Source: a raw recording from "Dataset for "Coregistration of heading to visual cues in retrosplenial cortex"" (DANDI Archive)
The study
The authors image calcium activity in posterior dysgranular retrosplenial cortex of awake, head-fixed mice inside a round, air-floated chamber with visual cues on its wall, asking how this cortex aligns the sense of heading with visual landmarks. Across the collection, heading relative to the wall is changed by a motor, the mouse's paws or turning the mouse; local excitatory neurons or incoming axons are imaged.

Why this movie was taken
It is one of many recordings, not chosen for its content. Female mouse SKKS127 (TITL-GCaMP6s, Slc17a7-Cre) expresses GCaMP6s in excitatory neurons; brightening reports calcium rises from firing. A motor turns wall and floor together around the mouse (first rotation block, lit according to the protocol). Full turns back to the starting heading are completed at 19.8 and 41.6 s; cue positions are not recorded. One two-photon fluorescence panel, greyscale, 1.63 µm per pixel, central crop. The clip has 150 frames, each averaging 4 raw frames, 0.4 s apart (0 to 59.6 s at 10 raw frames/s as in the paper; the file states about 20). Sideways motion was corrected, focus shifts remain; light smoothing, fixed contrast, no bleaching correction. The picture may be rotated or mirrored.

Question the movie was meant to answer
Does the activity of individual neurons vary with heading relative to the chamber, and if so, is it similar from turn to turn?

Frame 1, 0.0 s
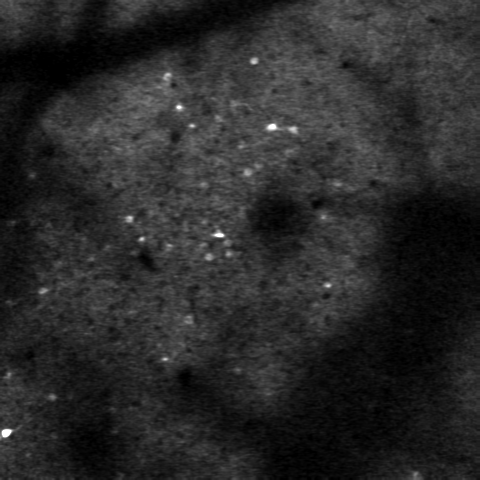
This is a patch of posterior dysgranular retrosplenial cortex in an awake mouse, where excitatory neurons sit in a dense mesh of dendrites and axons. From other work, retrosplenial cortex receives visual input and head-direction signals, and some of its neurons fire preferentially at particular headings, which could help anchor the sense of direction to landmarks. Spikes open voltage-gated calcium channels, and GCaMP6s brightens as calcium binds. Because calcium and indicator decay over a second or so, each neuron reports bursts of firing rather than single spikes. Here the motor turns wall and floor around a head-fixed mouse, so visual cues sweep past while the head stays still in the room. A heading-tuned cell should therefore light up at the same phase of each turn.

At the start, the population looks sparsely active: about two dozen compact bodies, probably somata with perhaps some processes cut in cross-section, stand out from a dim, grainy neuropil, and only a handful are very bright. These may be firing, or may simply hold much indicator or resting calcium; one frame cannot tell. Most neurons are probably near baseline and hidden in the neuropil. The broad dark bands are probably surface vessels, whose blood absorbs light and shadows the tissue below.

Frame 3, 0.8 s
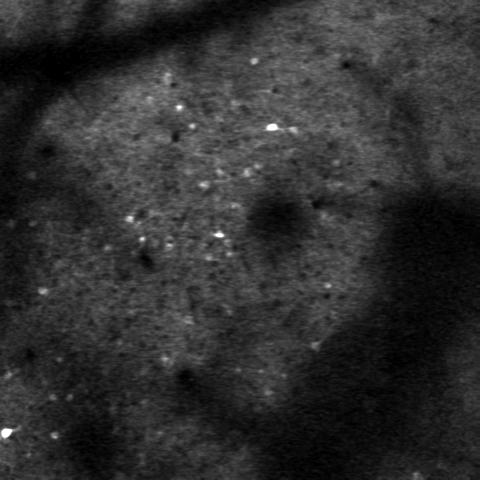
The whole patch brightens by about 14% in the first 0.8 s, and on top of that a few neurons probably change their firing. The rise runs through neuropil and even the vessel-shadowed tissue in proportion, so it may be a shared calcium rise in axons and dendrites or simply the start of the recording; it cannot be credited to particular cells. Several bodies in the central group, left of the round shadow, brighten beyond the neuropil in steps, one of them roughly doubling. That pace fits GCaMP6s filling with calcium during a short burst. Over the same time a cell below the central bright one and another on the far side of the shadow fade against the rising background, which fits calcium being pumped out after earlier firing.

The brightest bodies stay bright, so they may be firing steadily or simply hold much indicator or resting calcium. The fine neuropil pattern is otherwise preserved, which makes a focus shift an unlikely cause of the exchange. The chamber has turned only about 4% of a circle, so heading tuning cannot be judged yet; cells that brighten again near 20 s would support it.

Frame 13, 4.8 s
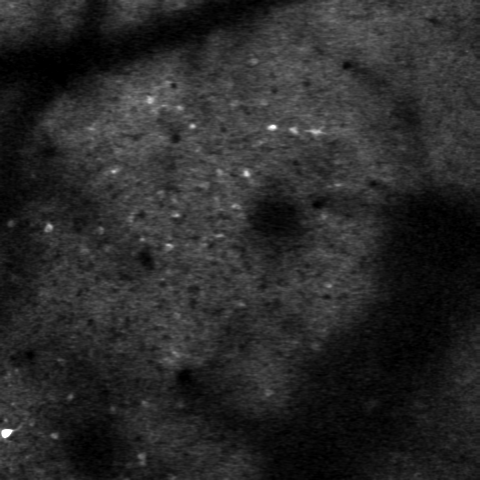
Activity is passing from one set of neurons to another, each probably firing for a second or two. The bright body left of the round shadow loses most of its signal by 2.8 s, so its brightness was probably recent firing, not just a heavy load of GCaMP6s. A neighbour nearer the shadow peaks around 1.6 s and fades. Another, above the shadow, then brightens from about 2.8 s and stays up, as a cell near the left margin rises to a peak around 4 s.

In the row above the shadow, the brightest body dims slowly while a branched structure at the far end lights up by 3.6 s. It could be another neuron or a dendrite of the same one. The main dark profiles hold their positions and contrast, so focus drift alone is unlikely to explain these changes.

With steady rotation, this covers about a fifth of a turn. Succession fits neurons preferring different headings, but also spontaneous or movement-related firing.

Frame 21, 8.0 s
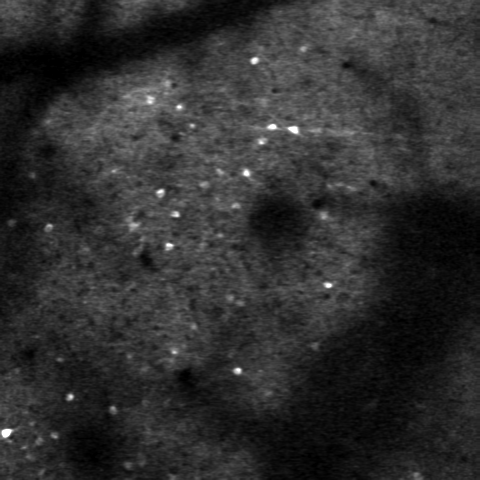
More neurons are now showing high calcium, and they join in sequence. A cell near the upper edge and one beyond the round shadow brighten by 5.2 s, two in the central group around 6.0 to 6.8 s, and two lower cells only by about 7.6 s. Most then stay bright, as expected if they keep firing or if slow GCaMP6s decay outlasts a burst. The neuropil brightens by about 13% between 4.8 and 5.6 s, just as recruitment begins, so a shared input to the patch probably rose too.

In the row above the shadow, the middle body brightens steadily while the branched structure beside it fades into a thin line leading away from that body. That makes a dendrite of this neuron more likely than a separate cell.

Few cells dim, so this looks more like recruitment than the earlier exchange. Staggered onsets argue against one focus jump, and the fine neuropil pattern stays the same, so slow focus drift is an unlikely cause. This is about 40% of a turn; only a repeat can separate heading tuning from arousal or movement.

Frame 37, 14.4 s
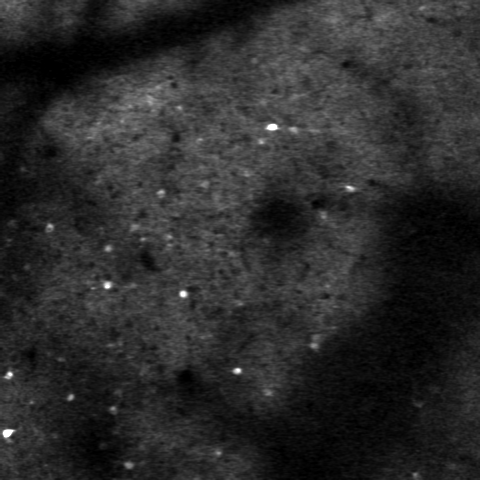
The group of neurons recruited earlier is falling quiet while a smaller, different set becomes active. Most cells left of the round shadow fade between about 9 and 12 s, as do those near the upper edge and beyond the shadow. Their staggered decline over a few seconds fits firing that stops while calcium is cleared and GCaMP6s slowly releases it.

A cell at the far upper side of the shadow brightens by 9.2 s and stays up. One at the lower left margin is clear by 11.2 s. Below the central group, one neuron flares near 11 s, dims, then flares again at 14.4 s alongside a newly bright neighbour, probably reflecting separate bursts.

In the row, the end body stays very bright while its neighbour and the thin process fade together, so these two bodies probably belong to different neurons.

Persistent cells and dark profiles make focus drift a weaker explanation for the earlier recruitment. At roughly 73% of a steady turn, heading tuning and a passing arousal bout both remain possible.

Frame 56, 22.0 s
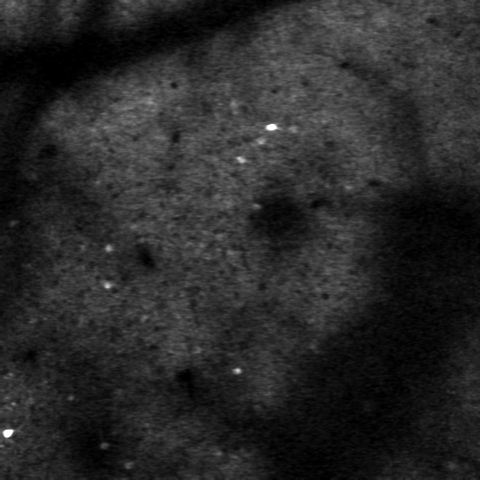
The population has become quieter as the chamber passes its starting heading at 19.8 s. The neuron that flared repeatedly below the central group loses its signal by about 18 s, and the cells on the far side of the round shadow and several at the lower left fade too. Their gradual decline fits firing that has stopped while calcium is cleared.

A few neurons take over. One just below the row of bodies rises at 15.6 s with a short process, peaks near 16.8 s and dims. A small body at the shadow's edge is clear by 18.4 s, and another neuron above the shadow appears only at 22.0 s.

The central group active at the start of the first turn is still quiet at 20.8 s, so these cells do not show a simple heading-locked response. Slow focus drift may hide some, though the larger dark profiles hold.

A thin bridge joins the row's two bodies at 18.4 s, so calling them separate neurons is now less secure.

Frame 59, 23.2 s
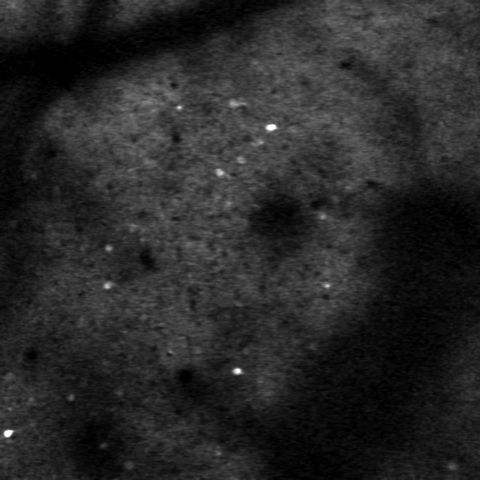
A new small set of neurons is becoming active early in the second turn, while one that had just fired falls quiet. Above the round shadow, the cell that appeared at 22.0 s dims over the next 1.2 s as its neighbour comes on by 22.4 s and stays bright. That fits one burst ending, with calcium being cleared, as another begins. Two cells beyond the shadow and a small one higher up rise over the interval. The lower cell also brightens, and a body with a short curved process strengthens, probably a soma with part of its dendrite.

A neuron above the shadow also brightened near 2.8 s, about the same phase of the first turn, but it lies about 40 µm from the newly active neighbour and is still dark now. They are therefore different cells, and neither shows a repeat at this heading.

Scattered changes in both directions favour firing over a single focus jump, although some dark profiles change shape slightly, so a small focus shift may contribute.

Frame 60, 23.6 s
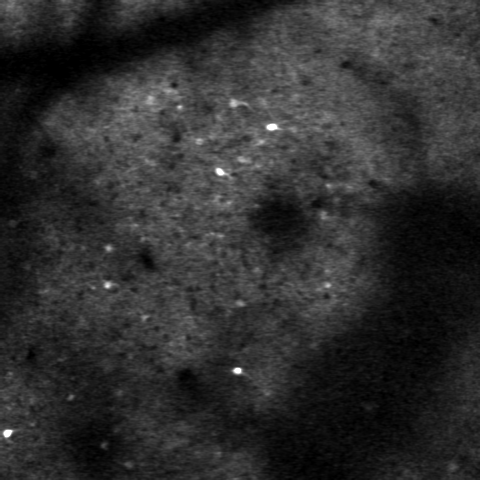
The whole patch brightens by about 18% within 0.4 s, and one neuron above the round shadow, the one that came on by 22.4 s, brightens far more than its surroundings. The general rise is roughly proportional across neuropil, shadowed tissue and distant cortex, and the fine neuropil pattern does not change more than usual. It is therefore better explained by a shared calcium rise in the dense mesh of axons and dendrites, perhaps with arousal or movement, than by a focus shift, although a brief change in collected light would look the same.

The strong neuron rises by about 60% over its local background. A renewed burst could do this: spikes let calcium into the soma and proximal dendrite, and GCaMP6s rises faster than it decays. Thin processes beside several bodies, including the curved one, and several faint bodies become easier to see at the same time. The general rise accounts for part of that, but one small cell in the upper group comes up from background to a clear signal, so probably joins by firing. At about 21% of the second turn, this remains a first response for the strong neuron, so tuning is unproven.

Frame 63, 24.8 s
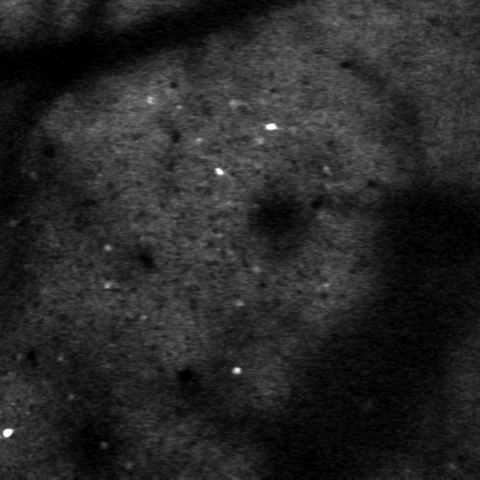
The patch-wide rise is dying away, while the two brightest neurons above the round shadow stay high. The neuropil returns to its earlier level by 24.8 s, over about a second, a pace that fits calcium being cleared and GCaMP6s releasing it after one shared transient. The body with the curved process dims steadily, and the lower bright cell and several faint bodies near the shadow weaken with it. The fine neuropil pattern is steady from step to step, so a change of focal plane is not needed to explain the fade, although a small one may add to it as the processes beside the bright cells thin out.

One change runs against it. Beyond the shadow, a small body with a short tail appears by 24.0 s and is dimmer by 24.8 s. That fits a brief burst, although a process passing through focus could look the same. The persistent pair may still be firing, or their calcium may not yet have cleared. At about 24% of the second turn, heading tuning remains unresolved.

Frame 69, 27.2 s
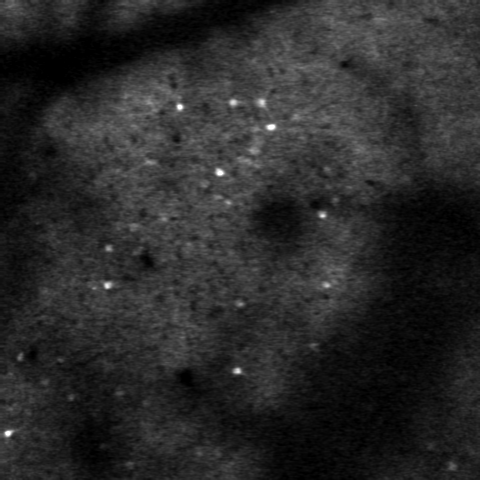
More neurons are showing high calcium about a third of the way through the second turn, and their onsets are staggered. Two cells beyond the round shadow rise by 25.6 s; the one farther below it dims again by 27.2 s, as after a brief burst, while the one at its edge stays up. A small cell in the upper group climbs from 26.0 s, and a lower cell near the left side also strengthens.

A thin process, probably a dendrite, appears by 25.6 s beside the brighter cell above the shadow and leads to a fork. By 27.2 s the fork looks like a compact body and the upper cells sharpen together, just as the fine neuropil pattern changes abruptly and small dark profiles lose contrast. The last step is therefore a real jump in depth.

The cell beyond the shadow that rises at 25.6 s, about 27% of this turn, sits where one rose at 5.2 s, about 24% of the first. The upper cell that came on at 5.2 s is a different one from the cell climbing now. One repeat modestly favours heading-related firing, but arousal or focus could contribute.

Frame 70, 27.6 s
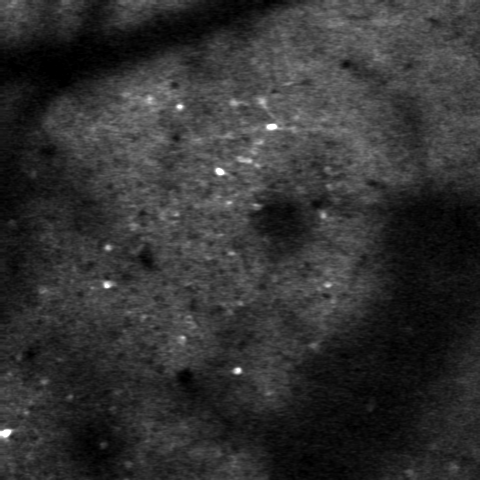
Two things happen in this 0.4 s: the tissue moves back from a brief jump in depth, and the whole patch brightens by about 19%. The upper cell to one side of the brightest neuron and its partner, the cell at the edge of the round shadow and a small lower body all dim together, against the rising background and faster than GCaMP6s usually releases calcium. Meanwhile short processes sharpen near the brightest neuron, small bodies appear elsewhere and dark profiles regain their contrast, as expected when the original plane returns. The general brightening also makes small bodies easier to see; it is probably in part a shared calcium rise in the neuropil.

The upper cell again looks like a fork, with a thin process running toward the brightest neuron. Its compact look at 27.2 s was therefore probably a matter of focal plane, and it may be a dendritic branch of that neuron, so I would not count it as a separately recruited cell.

The brightest neuron and the one nearer the shadow stay strong, so their calcium probably remains high. At about 36% of the second turn, this step adds little evidence about heading tuning.

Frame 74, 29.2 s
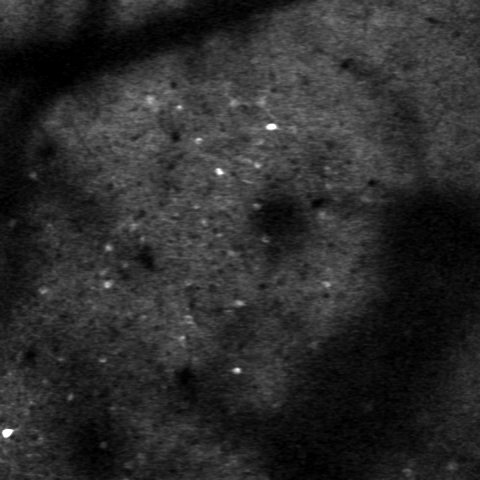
A patch-wide calcium rise peaks at about 28.0 s and then falls away, while two neurons above the round shadow keep high calcium. The neuropil loses about a sixth of its brightness by 29.2 s, over about a second, as expected when a shared transient ends and GCaMP6s releases its calcium. The brighter neuron barely changes, so it is probably still firing. Its partner nearer the shadow dims slightly, and two cells at the lower left fade over about 1.6 s, a pace that fits calcium clearance after firing stops.

By 28.0 s a small body to one side of the pair and another below the shadow appear and then persist, just as an upper-left cell drops. The fine neuropil pattern is unusually steady over these steps, so the exchange is more likely brief bursts starting and ending than another focus shift. The thin process leading to the fork then fades with the neuropil.

At about 42% of the second turn, the central recruitment seen near 8 s, a similar phase, has not returned. That favours a passing arousal or movement bout over heading tuning for that group, unless slow focus drift since then hides it.

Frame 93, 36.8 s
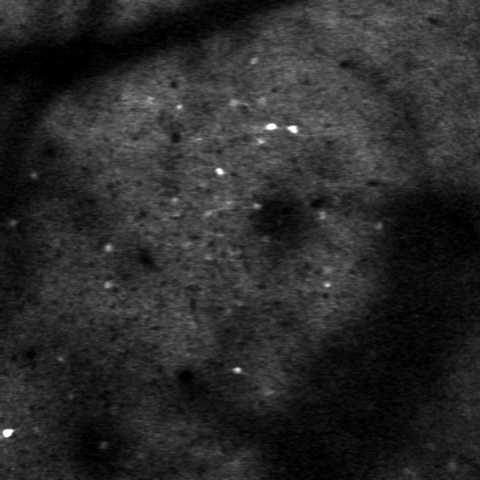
Activity is being handed around among a few neurons above the round shadow, while the wider population stays quiet. The brightest neuron fades from 31.2 s and is at less than half its signal by 34.4 s, then is strong again by 35.6 s, as if calcium was cleared after one burst and a second followed. During its dip a neighbour turns on, faint at 32.8 s and bright by 34.4 s, and both are bright at the end. Their different timing favours separate neurons, although a thin bridge joins them at 35.6 s. Between the pair and the shadow, another structure flares at 31.6 s, turns ring-like and fades, perhaps a soma with its nucleus free of indicator.

Focus may contribute: the lower-left cells fade and return, and a thin process appears by 35.6 s.

The brightest neuron is high through the first half of this turn and again from about 72%, so a single narrow heading preference explains it poorly. The neighbour comes on at about 60–70% of this turn, whereas in the first turn it peaked at about 35–50% and was dim at 73%. It therefore does not repeat either.

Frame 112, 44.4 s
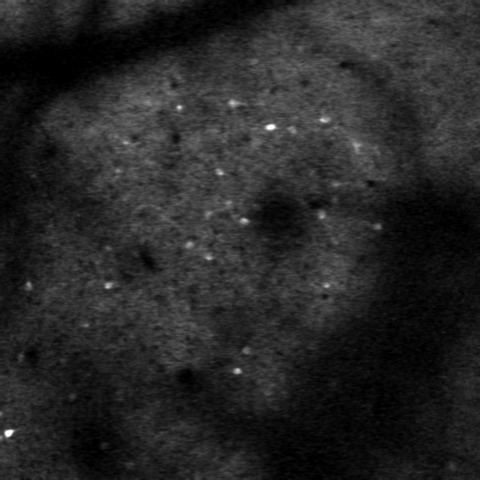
Activity is passing to new neurons as the chamber completes its second turn at 41.6 s, while the brightest neuron above the round shadow stays high throughout. Its neighbour holds its signal until 40.8 s, then fades by 43.2 s, as expected if it stops firing and clears its calcium. This divergence further supports two separate neurons, despite the thin bridge.

A cell at the shadow's near edge is faint at 39.2 s, peaks around 41.2 to 42.8 s, just as the turn is completed, and then weakens. A small body at the shadow's edge also appeared near 18.4 s, but it lies about 30 µm away and both are visible together at 42.4 s, so this is a different cell and not a repeat. Beyond the pair, another neuron comes on between 42.0 and 43.2 s, and a fuzzy, possibly dendritic structure follows by 44.4 s.

The brightest neuron now spans most headings, weakening sharp tuning further. Thin processes come and go, so focus still contributes.

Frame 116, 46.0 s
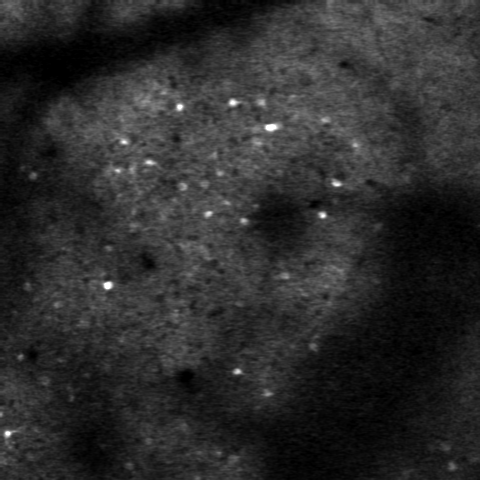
More neurons are showing high calcium early in the third turn, but a change of focal plane probably accounts for much of the increase. In the upper group, a thin structure becomes discernible at 44.8 s and strengthens through 46.0 s, which fits building activity in a cell or its dendrite. A cell between this group and the round shadow instead peaks around 44.8 s and is dim by 46.0 s, as expected when a burst ends and calcium is cleared. The brightest neuron stays high, again arguing against a narrow heading preference.

Between 45.6 and 46.0 s, several bodies sharpen together, a neighbouring process looks like a compact body, faint rings appear, and two cells below the group are lost. The fine neuropil pattern changes abruptly at the same step, so the focal plane has jumped.

A cell beyond the shadow rises by 44.8 s, about 14% of this turn. It is not one of the two that rose on that side early in the second turn. A cell at its position did brighten near 3 s, about 16% of the first turn, but stayed dark at that heading in the second, so it is at best a partial repeat.

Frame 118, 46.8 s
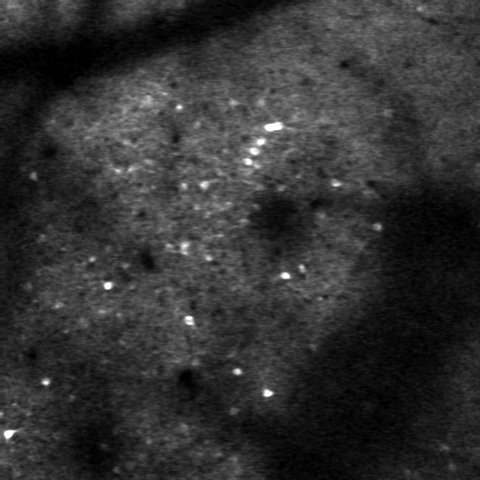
The focal plane has slid to a different depth, so a partly different set of neurons is being sampled. Within 0.8 s, two cells in the upper group and several beside the round shadow lose about half their signal or more, too fast and too coordinated for GCaMP6s decay. Meanwhile three bodies line up between the brightest neuron and the shadow, faint at 46.4 s and strong by 46.8 s, and a pair appears below the central group. The neuropil turns streakier, brightens by about 15% and some small dark profiles change, as expected if the brain shifted, perhaps because the mouse moved.

Firing probably contributes too: a cell below the shadow and two lower cells were already visible at 46.0 s and climb in place over both steps. The three lined-up bodies might also be bursting, as neighbouring somata or parts of one dendrite.

The brightest neuron stays high and now has a second bright body against it. At about 26% of this turn, newly bright cells say little about heading tuning.

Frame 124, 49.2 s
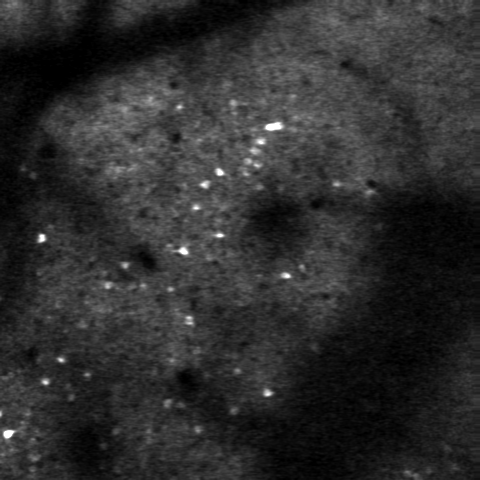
Several neurons in the central group, left of the round shadow, are now showing high calcium about a third of the way through the third turn. One below the group flashes at 47.2 s, drops at 47.6 s and is strong again from 48.0 s, as do others more weakly. Neighbouring bodies and processes alternate with them, so those reversals are probably the focal plane moving back and forth. From 48.0 s the newly visible cells mostly persist, and a neuron near the left margin climbs steadily after 48.0 s, which fits firing better.

The lined-up bodies near the brightest neuron fade unevenly. The nearest holds until 48.8 s while the other two weaken earlier, more like separate neurons than one dendrite, though a tilted process is possible. Two lower cells also dim over a second or two, consistent with calcium clearance.

The central area was also recruited at about 28–41% of the first turn, against 30–37% here, but mostly through other cells: the bodies bright now lie some 20–40 µm from the earlier ones, and the earlier ones are mostly dark. The shared timing is therefore not a repeat by individual neurons; arousal, movement or a different focal plane remains likely.

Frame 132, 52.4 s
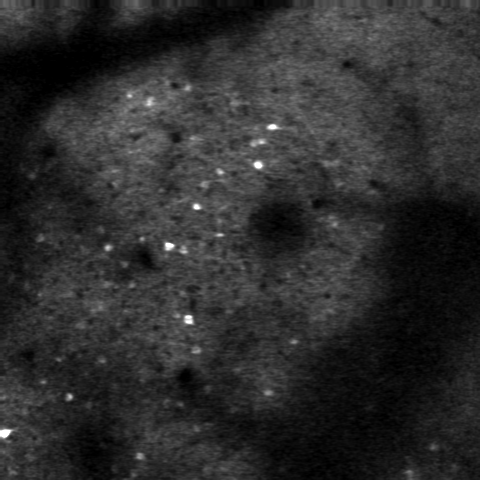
Activity is passing between close neighbours as the third turn passes its halfway point, amid a patch-wide rise and a jump in depth. Beside the brightest neuron, the nearest of the lined-up bodies stays strong until about 50.8 s, then drops within one step at 51.6 s and returns only as a faint pair. Meanwhile the body nearest the round shadow turns on within about 0.4 s at 50.8 s and stays strong. Because it rose before the jump, these opposite courses still support separate neurons over a single dendrite.

The neuropil brightens by about 12% around 50.8 to 51.2 s, probably a shared calcium rise. At 51.6 s its fine pattern changes more than at any other step, and several cells lose most of their signal at once. One recovers by 52.4 s, too quickly for clearance and a new burst, so the focal plane moved and came back. Below the central group, one cell gives way to the body beside it, but part of that exchange belongs to the same jump.

The left-margin cell and one below the shadow fade gradually, as after bursts. The dimming of the central group at about 49–54% of this turn is mostly that jump, so it adds nothing to the case for heading tuning.

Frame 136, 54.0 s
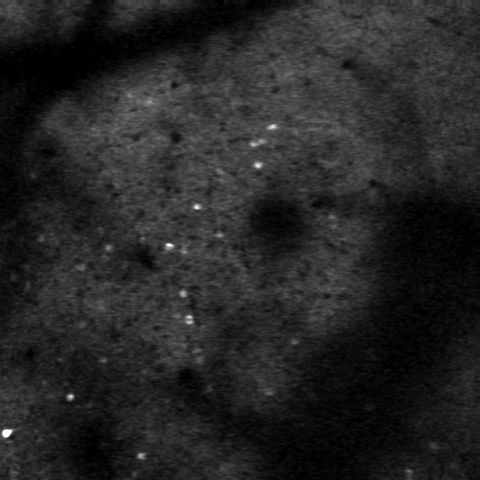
The patch is probably settling toward quiet at about two-thirds of the third turn, with one clear newcomer. The two strong neurons above the round shadow, several central cells and the upper-left pair all dim steadily from 52.8 s, a pace compatible with GCaMP6s decay as calcium is cleared. But the neuropil dims by about a tenth with them while the larger dark profiles hold, so reduced input to the whole patch, or a small focus or light-collection change, may explain part of the fade.

Against this trend, a neuron below the central group comes on by 52.8 s and persists, and another near the left side appears with it, peaks around 53.2 s and weakens, like a short burst. The neuron below the group sits exactly where one flared from about 10 to 18 s, at roughly 50–90% of the first turn with its peak near 73%, against 59–66% here. It is probably the same cell, but it stayed dark throughout the second turn, so it has responded in two turns of three over a broad range of headings. Its abrupt onset, soon after a jump in depth, could also be partly a focus shift.

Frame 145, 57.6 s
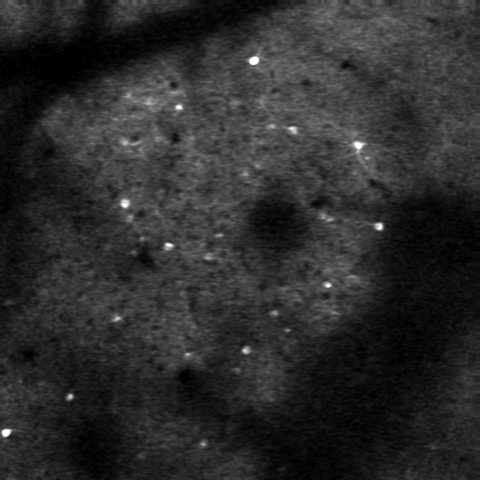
Activity passes to a largely new set of neurons between about 66% and 88% of the third turn. The strong cells above the round shadow and those below the central group fade through 55.2 to 56.0 s, consistent with calcium clearance. One cell below and beyond the shadow is visible by 55.2 s; an upper-edge cell, an upper-left one and a branched neuron beyond the shadow appear by 56.0 s.

So many joint onsets could reflect a shared input or a small focus shift, but some responses then build over about two seconds. The branched neuron brightens through 57.6 s as processes become clearer beside its soma, which fits calcium rising in soma and proximal dendrites during sustained firing. A cell at the shadowed far margin also climbs.

The long-bright neuron finally dims while its neighbour in the row rises from 55.6 s, about 75–88% of this turn. The same neighbour was bright from about 66% to the end of the second turn, but in the first it peaked at about 35–50% and was dim near 73%; the body bright then was the long-bright one. It is therefore a repeat in only two turns of three.

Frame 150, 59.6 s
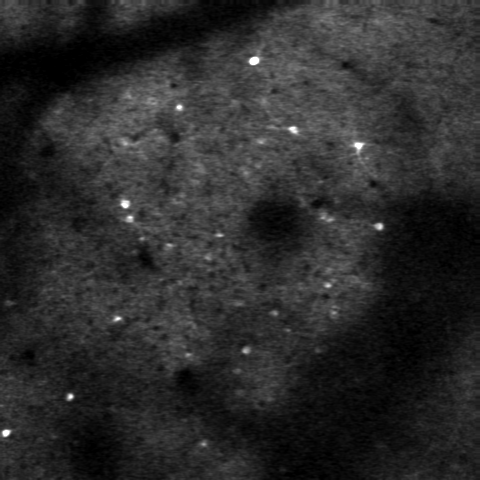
Activity keeps shifting between individual neurons as the third turn nears its end. To the left of the round shadow, one cell loses about half its signal over 1.2 s, as expected when firing stops and calcium is cleared. Meanwhile, a small body just below a steadily bright cell brightens over several steps, fitting a gradual build-up of calcium during a new burst. A lower-left cell also strengthens as one below and beyond the shadow dims. The branched neuron stays bright, so it may still be firing.

Above the shadow, the newer body in the row stays strong while the long-bright neuron beside it fades to a faint thin remnant. A process still seems to link them, but the two bodies lie about 35 µm apart and have often brightened and faded independently, so they are best read as two neurons. The fine neuropil pattern is steady here, so most of these changes are probably firing.

By the end, with the third turn almost complete, activity has varied strongly between neurons. A few show partial repeats, but under three turns with earlier focus jumps and no cue positions cannot establish heading tuning.

